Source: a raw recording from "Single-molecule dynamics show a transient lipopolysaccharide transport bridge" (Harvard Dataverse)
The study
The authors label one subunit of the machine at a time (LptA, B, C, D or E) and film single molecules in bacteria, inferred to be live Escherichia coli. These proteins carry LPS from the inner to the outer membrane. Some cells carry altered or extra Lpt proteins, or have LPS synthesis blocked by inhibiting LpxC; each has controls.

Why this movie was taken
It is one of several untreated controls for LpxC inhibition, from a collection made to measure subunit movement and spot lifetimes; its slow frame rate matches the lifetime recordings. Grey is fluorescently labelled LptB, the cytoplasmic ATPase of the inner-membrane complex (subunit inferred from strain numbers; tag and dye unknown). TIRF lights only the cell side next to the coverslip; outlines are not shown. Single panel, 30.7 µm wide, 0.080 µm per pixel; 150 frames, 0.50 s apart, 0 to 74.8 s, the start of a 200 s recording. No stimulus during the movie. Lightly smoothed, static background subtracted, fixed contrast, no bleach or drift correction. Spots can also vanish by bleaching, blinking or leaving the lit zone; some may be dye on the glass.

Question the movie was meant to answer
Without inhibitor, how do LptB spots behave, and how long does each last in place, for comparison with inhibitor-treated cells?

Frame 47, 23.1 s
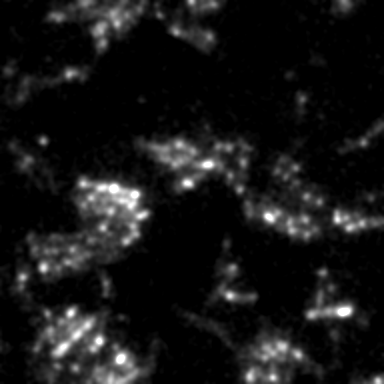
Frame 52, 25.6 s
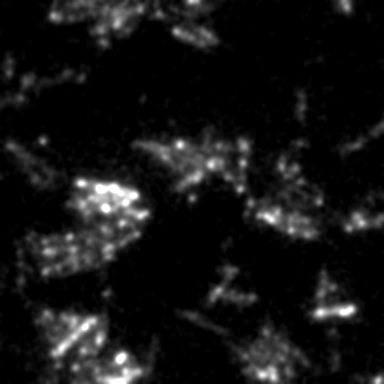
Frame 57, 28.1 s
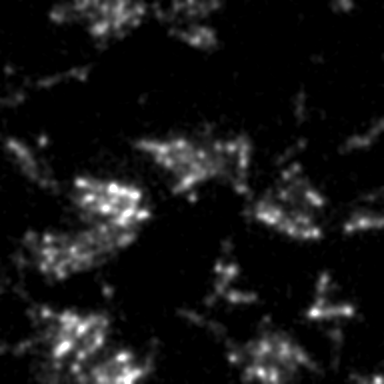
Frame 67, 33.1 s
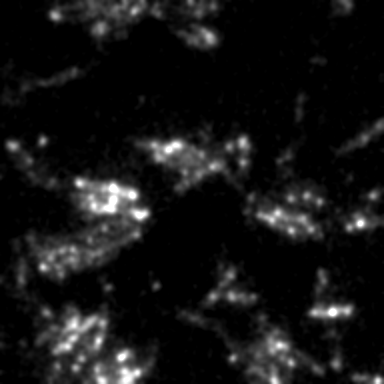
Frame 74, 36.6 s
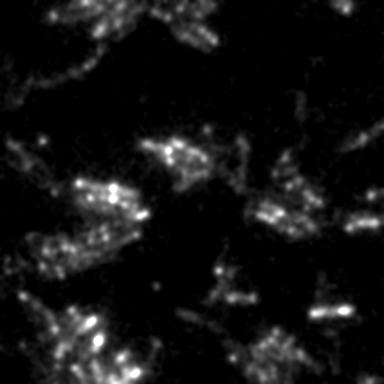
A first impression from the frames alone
An LptB site at a rod end empties and is later refilled in the same place. Frames: a compact spot stands at this end from about 23 to 40 s, is lost in haze in the sampled frames at 42.7 to 46.7 s, and a spot is back within roughly 0.2 µm by about 49.7 to 51 s, lasting to the end. Known: outer-membrane proteins move little in E. coli, so LptD/E could act as fixed docking points. Inference: different LptB complexes may bridge in turn to one lasting outer-membrane partner, so the site would outlive each bridge. Pole geometry or simple crowding could also do this.

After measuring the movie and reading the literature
Spot at rod tip goes and returns
At the tip of one bacterium a glowing LptB spot disappears for about 6.5 seconds and a spot then appears in nearly the same place; whether that is the same molecule, a chance visitor to a crowded tip or a lasting docking point being refilled cannot be told from these movies.

The tests that would settle this cannot be run here: LptD in a second colour, the identity of each molecule, and the dye's blinking rate. What follows is limited by that.

LptB powers lipopolysaccharide export from the inner membrane; a stationary LptB spot may be a complex bridged to a partner in the outer membrane. The first reader proposed that a place at a rod end is emptied and then refilled, so that the site outlives each bridge.

Seen: at one rod end, one vacancy and one return. A spot arrives at frame 45, slides outward about 0.35 um, and stays to frame 83. For 13 frames, about 6.5 s, no spot stands at the tip; aperture signal falls from 187 to 63. A spot is back from frame 97 to the end. The positions differ by 0.16 um uncorrected and 0.06 um after an uncertain drift correction. The second spot is about 28% dimmer. The processing of the excerpt would not produce this gap, though projection of a rod end may make nearby positions look like one.

Not seen: whether it is the same molecule, and whether anything lasting holds the place.

I counted returns of stationary spots in six movies against a null matched to local density. Within 0.24 um, returns after 3-10 s exceed chance in 6 of 6, after 10-25 s in 2 of 6, after 25 s in 0 of 6. Within 0.12 um the numbers are 6, 4 and 1 of 6. In the three untreated movies tight long-gap returns are 32 against 30.3 expected, with only 4 against 9.5 in this one. That does not support lasting sites in untreated cells, and the short-gap excess is what blinking or a brief excursion would give. Against this reading, tight medium-gap returns here are 15 against 7.6, and the inhibited movies give 46 against 27.9 at long gaps. Flickering of static spots around the detection threshold may explain these, but was not separated. The test is weak: 10 injected long-gap revisits went undetected, 20 were marginal and 40 were clear. So the proposal's own refuting condition, returns no commoner than local density gives, is met only at long gaps in untreated cells.

I judge a return without a lasting partner most likely (about 78%): a visitor to a crowded tip, or the same LptB. The opposite end of the band also refills. Serial docking is about 12-14%.

The source paper could not be opened. The nearest opened paper (PMC11912417) reports LptD islands in an immobile outer membrane; successive LptB occupancy of one place would be the new part, and it is not demonstrated.

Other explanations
1. Lasting outer-membrane docking point bridged in turn by different LptB complexes, about 14%. For: near co-location at 1 of 1 site, dimmer second spot, tight excess at short and medium gaps, immobile outer-membrane proteins (established). Against: no long-gap excess in untreated cells, first spot moved, excess no weaker in inhibited cells. Untested: LptD position; molecule identity.
2. Blinking or a short excursion of the same molecule (about 38%, above). For: short-gap excess in 6 of 6; inward spot at frames 84-85. Against: dimmer return. Off-cell dwells return in 2 of 35 in this movie, which speaks weakly against frequent blinking, but the off-cell dye state may differ.
3. Geometry and crowding (about 40%, above). For: long gaps match density in untreated cells; both ends refill. Against: does not explain short-gap tight excess.
4. Detection flicker: may cause much of the population excess, since few events in inhibited movies meet the strict vacancy rule (7, 0, 6). Excluded at this site by the aperture drop.
5. Focus or drift, about 3%: drift up to 2.2 px over the movie; neighbours persist in the gap.
6. Dye on glass, about 5%: the first spot moved.

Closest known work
Nearest opened: PMC11912417 (passages): LptD forms islands scattered in the E. coli outer membrane; OmpF and LPS are immobile. It makes fixed docking islands plausible; it did not image LptB turnover. What would be left as new is successive occupancy of one such place, which is not shown here.
PMC5147803 (passages): inner-membrane TonB and outer-membrane FepA confined to 0.27 and 0.18 um radii; confinement alone can keep a molecule within about 0.2 um. Different machine.
PMC11898776 (passages): live LPS transport by labelled lectin; cites the source.
PMC10842706: source, tried, not openable.
PMC7536177 (abstract only): some fluorophores blink with cycles of several seconds. Dye here unknown.

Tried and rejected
- Checks: box misplaced, discarded.
- Uniform jitter null ignores edges and density; replaced by a density-matched null. Time-shuffle null gave a smaller excess.
- An earlier draft said excess was confined to 3-10 s and that displacements had no tight peak. Both were too strong: 10-25 s excess appears in 2 of 6 movies at 0.24 um and 4 of 6 at 0.12 um, and within-1-px returns exceed the null in all six (for example 16 vs 9.4 here, 42 vs 12.1 in other6).
- Strict-vacancy returns within 1 px in untreated movies, 13 of 88, and 10 of 58 under a stricter rule, have no equally strict null and are not used as a test.
- Injection control: both dwells recovered in 29 of 40 pairs, 24 of 29 within 1 px.
- Single-frame Gaussian fits hit width bounds; not used for position.

